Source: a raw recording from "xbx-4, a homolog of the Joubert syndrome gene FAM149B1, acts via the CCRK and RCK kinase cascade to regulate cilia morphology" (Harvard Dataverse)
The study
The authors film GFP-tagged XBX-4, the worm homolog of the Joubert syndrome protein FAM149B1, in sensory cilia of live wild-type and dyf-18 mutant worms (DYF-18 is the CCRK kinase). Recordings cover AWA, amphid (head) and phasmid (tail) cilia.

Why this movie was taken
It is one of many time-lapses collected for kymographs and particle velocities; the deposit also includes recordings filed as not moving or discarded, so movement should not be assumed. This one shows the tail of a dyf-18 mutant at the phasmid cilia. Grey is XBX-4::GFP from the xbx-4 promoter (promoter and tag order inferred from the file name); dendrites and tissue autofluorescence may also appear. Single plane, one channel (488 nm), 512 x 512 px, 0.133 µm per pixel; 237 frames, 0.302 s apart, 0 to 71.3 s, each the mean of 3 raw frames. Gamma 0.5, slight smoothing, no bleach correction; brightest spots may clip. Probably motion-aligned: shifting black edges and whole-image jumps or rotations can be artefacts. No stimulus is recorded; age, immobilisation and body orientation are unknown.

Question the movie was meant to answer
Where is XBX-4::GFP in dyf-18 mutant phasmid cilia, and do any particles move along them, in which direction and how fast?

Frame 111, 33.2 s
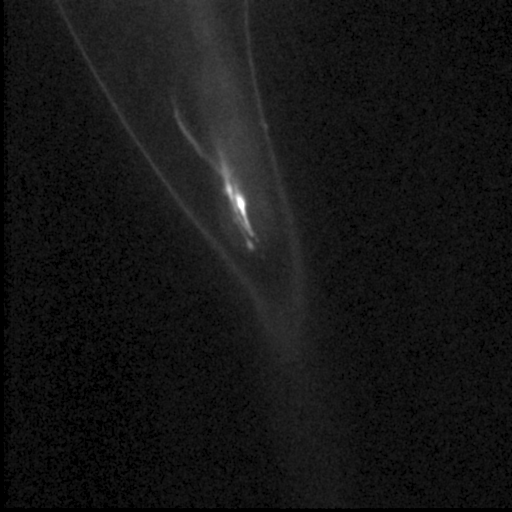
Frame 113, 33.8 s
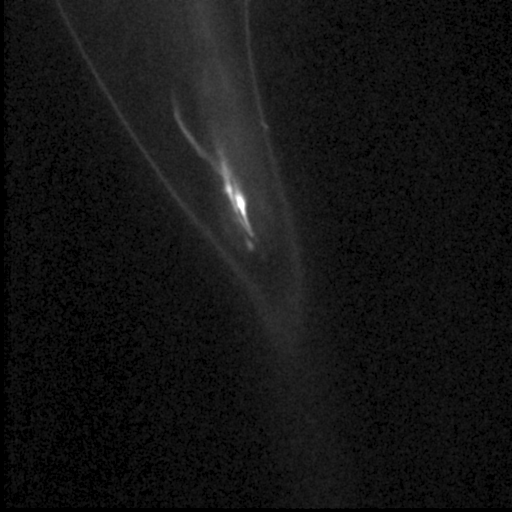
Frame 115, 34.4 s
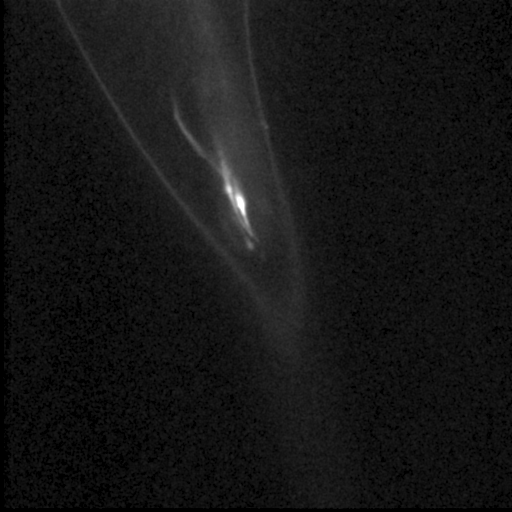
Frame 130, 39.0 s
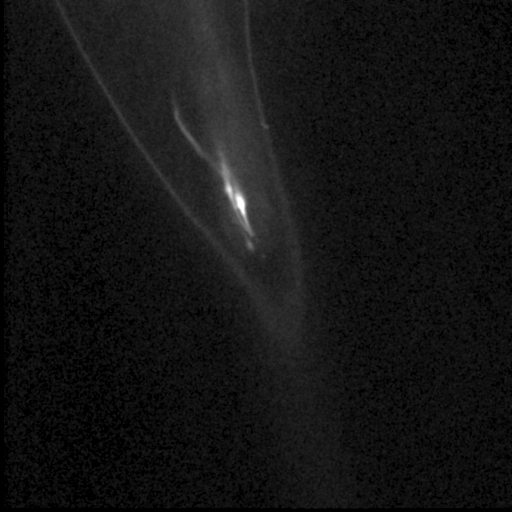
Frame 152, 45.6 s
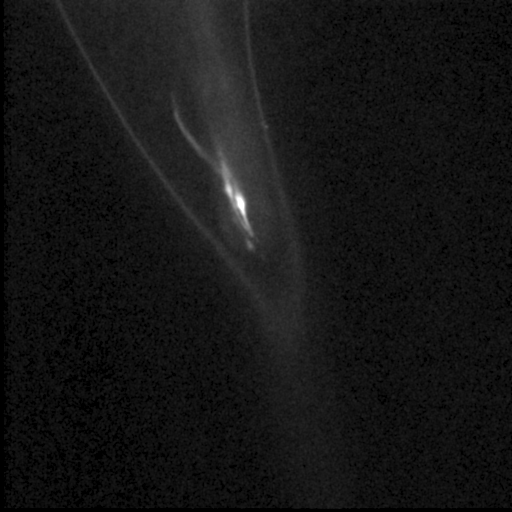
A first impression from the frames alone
Faint XBX-4::GFP patches creep toward the tip at about a quarter of a micrometre per second. My earlier notes followed two patches moving tailward at 0.26 to 0.27 µm/s, each only 10 to 20% brighter than the process. The steady base and bulb hide them from casual view, and the contact sheets alone do not show them well. From other work, anterograde IFT runs at about 0.7 to 1.2 µm/s, and kinesin-II working alone in worm cilia runs at about 0.5 µm/s. These patches are therefore slower than either known motor mode. I infer three possible causes: trains braked by loss of the DYF-18/DYF-5 pathway, XBX-4 on slow-moving axonemal or membrane material, or brief hitchhiking that averages to a low speed. The main caveat is that the clearest runs begin within seconds of the 33 s focus or posture shift. Slow settling could slide the apparent contact between the inner and brighter processes and imitate movement.

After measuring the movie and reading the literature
Slow outward movement in some mutant worm cilia
In three of four recordings of tail cilia from worms lacking the kinase DYF-18, faint patches of the protein XBX-4 moved towards the tip at about 0.2 to 0.3 micrometres per second; two recordings of normal worms showed no equally strong slow movement, which is too few to say the mutation causes it.

No marker for transport trains or motors was filmed, and there are no dyf-5 or rescue movies here, so the cause of the movement is untested. What is seen is the movement itself, in three of four dyf-18 recordings.

In the main movie, the inner process is steady from about frame 113, and faint patches slide tailward along it. Three runs give 0.30, 0.19 and 0.20 µm/s, each about 10% above the process. Correlation is 0.515 tailward and 0.085 for the mirror direction, with a shuffle maximum of 0.36. The pooled speed is about 0.18 µm/s, from only three blocks. The reader's worry about settling after 33 s does not hold: the process does not shift sideways, neighbouring lines lack the signal, and one run comes 20 s later. Not every cilium shows it: the brighter process is marginal and the left one shows no slow peak. Frames before 113 prove nothing.

Two other dyf-18 movies (161 and 186) show the same thing at 0.30-0.34 µm/s. The third (170) does not, although an added 10% stream would have been found, so it counts against a uniform effect. Neither of two wild-type movies has a comparable slow stream, and 10% streams added to both were recovered. But one of them, wt_216, has a faint signal at 0.22-0.55 µm/s at or just above its null limit, and the added-stream test does not cover fainter streams or losses to focus and jitter. Three of four against none of two is too few to establish a genotype effect; I put it at about 65%.

Averaging cannot explain it: each frame is the mean of three raw frames (0.3 s), in which a patch at 0.2 µm/s moves only 0.06 µm. It is a single plane with no projection. Short fast hops could be blurred, but the tracks are near-linear. The stack was probably aligned by the authors, yet a whole-image shift could not move patches along one process while its neighbours stay still.

The likeliest cause is XBX-4 riding trains slowed by loss of the DYF-18/DYF-5 pathway, at about even odds. The nearest paper I opened, PMC9391949, places DYF-18 above DYF-5 and XBX-4 above DYF-18 but reports no XBX-4 movement. The title of Burghoorn 2007 says dyf-5 mutation slows kinesin-2. MOK knockdown in mammalian cells does the opposite. The source paper could not be opened, but its record says velocities were quantified in both genotypes. The finding is therefore real but probably expected, and filming XBX-4 together with an IFT-B protein or OSM-3 would settle the cause.

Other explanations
1. Settling or sliding contact after the 33 s shift (about 2%). For: clearest runs start soon after. Against: sub-0.1 px stability, constant lateral position, run at 180-208, repeats in other worms.
2. Noise, filtering or averaging (about 2%). For: patches only about 10% bright; tiny tailward peaks on control lines. Against: nulls and recovery of added streams at the right speed.
3. Slow transport by ordinary variation between worms, anaesthetic or temperature, unrelated to DYF-18 (about 20%). For: 2 wild-type worms only, one dyf-18 worm negative, conditions unrecorded. Against: three mutants positive.
4. XBX-4 on slow membrane or axonemal material rather than trains (about 15%). For: broad slow patches. Against: one direction, recurrent. Untested.
5. Brief hitchhiking on normal-speed trains averaging to a low speed (about 11%). For: low contrast could hide short fast runs. Against: near-linear tracks, no faster peak in the three positive movies.

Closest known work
Nearest opened: PMC9391949 (opened): DYF-18 acts upstream of DYF-5, XBX-4 regulates DYF-18, and loss of these kinases elongates cilia partly through IFT. Same pathway; no XBX-4 movement or speeds. Left as new relative to it: a measured slow tailward XBX-4 speed in 3 of 4 dyf-18 phasmid movies, which the source authors have probably measured too.
PMC8692433 (source, not opened): same reporter, genotype and cilia; velocities quantified according to the record, values unknown.
Burghoorn et al. 2007 PNAS (no PMC id found, not opened; title only, in references of PMC5846859): DYF-5 mutation reduces kinesin-2 speeds. Same direction; differs in gene and in following motors.
PMC3555793 (opened): MOK knockdown raises anterograde IFT from about 0.4 to 0.6 µm/s in mammalian cells, MRK knockdown has no effect; opposite direction.
PMC5846859 (passages opened): CDKL-1 and cilium length; says ICK affects IFT speeds; no XBX-4.
PMC11217292 (passages opened): dyf-5 mutations suppress hyperactive OSM-3; no XBX-4.
PMC13126320 (passages opened): xbx-4 behaviour; no transport in the passages read.
PMC12020746 (OSM-3 regional motility; could not be opened).

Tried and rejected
- Settling after 33 s: rejected.
- Equal streaks in cuticle, tissue or neighbouring lines: none of comparable strength.
- First spectra of other movies were distorted by brightness steps (170 near frame 140; wt_229 near 135-150 and 228); redone on stable segments with whole-cilium flicker removed. The segments were chosen by me after seeing the steps.
- Movie 170: no slow peak over the full stretch; short halves peak at 0.25-0.30 (r=0.07-0.11, not null-tested); full-stretch peaks near 1.05 (r=0.092, null95 0.088) and -0.85 µm/s (r=0.077) are at the noise limit.
- Limit of the wild-type test: streams were added after registration and sampling, at 10% and 20% only. Fainter slow streams, or loss through focus and jitter (many shifts above 0.7 px in both wild-type movies), are not excluded.
- Retrograde: no clear peak in the main movie; a faint V-shaped trace near frames 203-218 is not interpretable.
- Frames 1-56: weak peaks (left 0.85, bright -1.15, inner 0.15 µm/s), untested against nulls, not claimed.

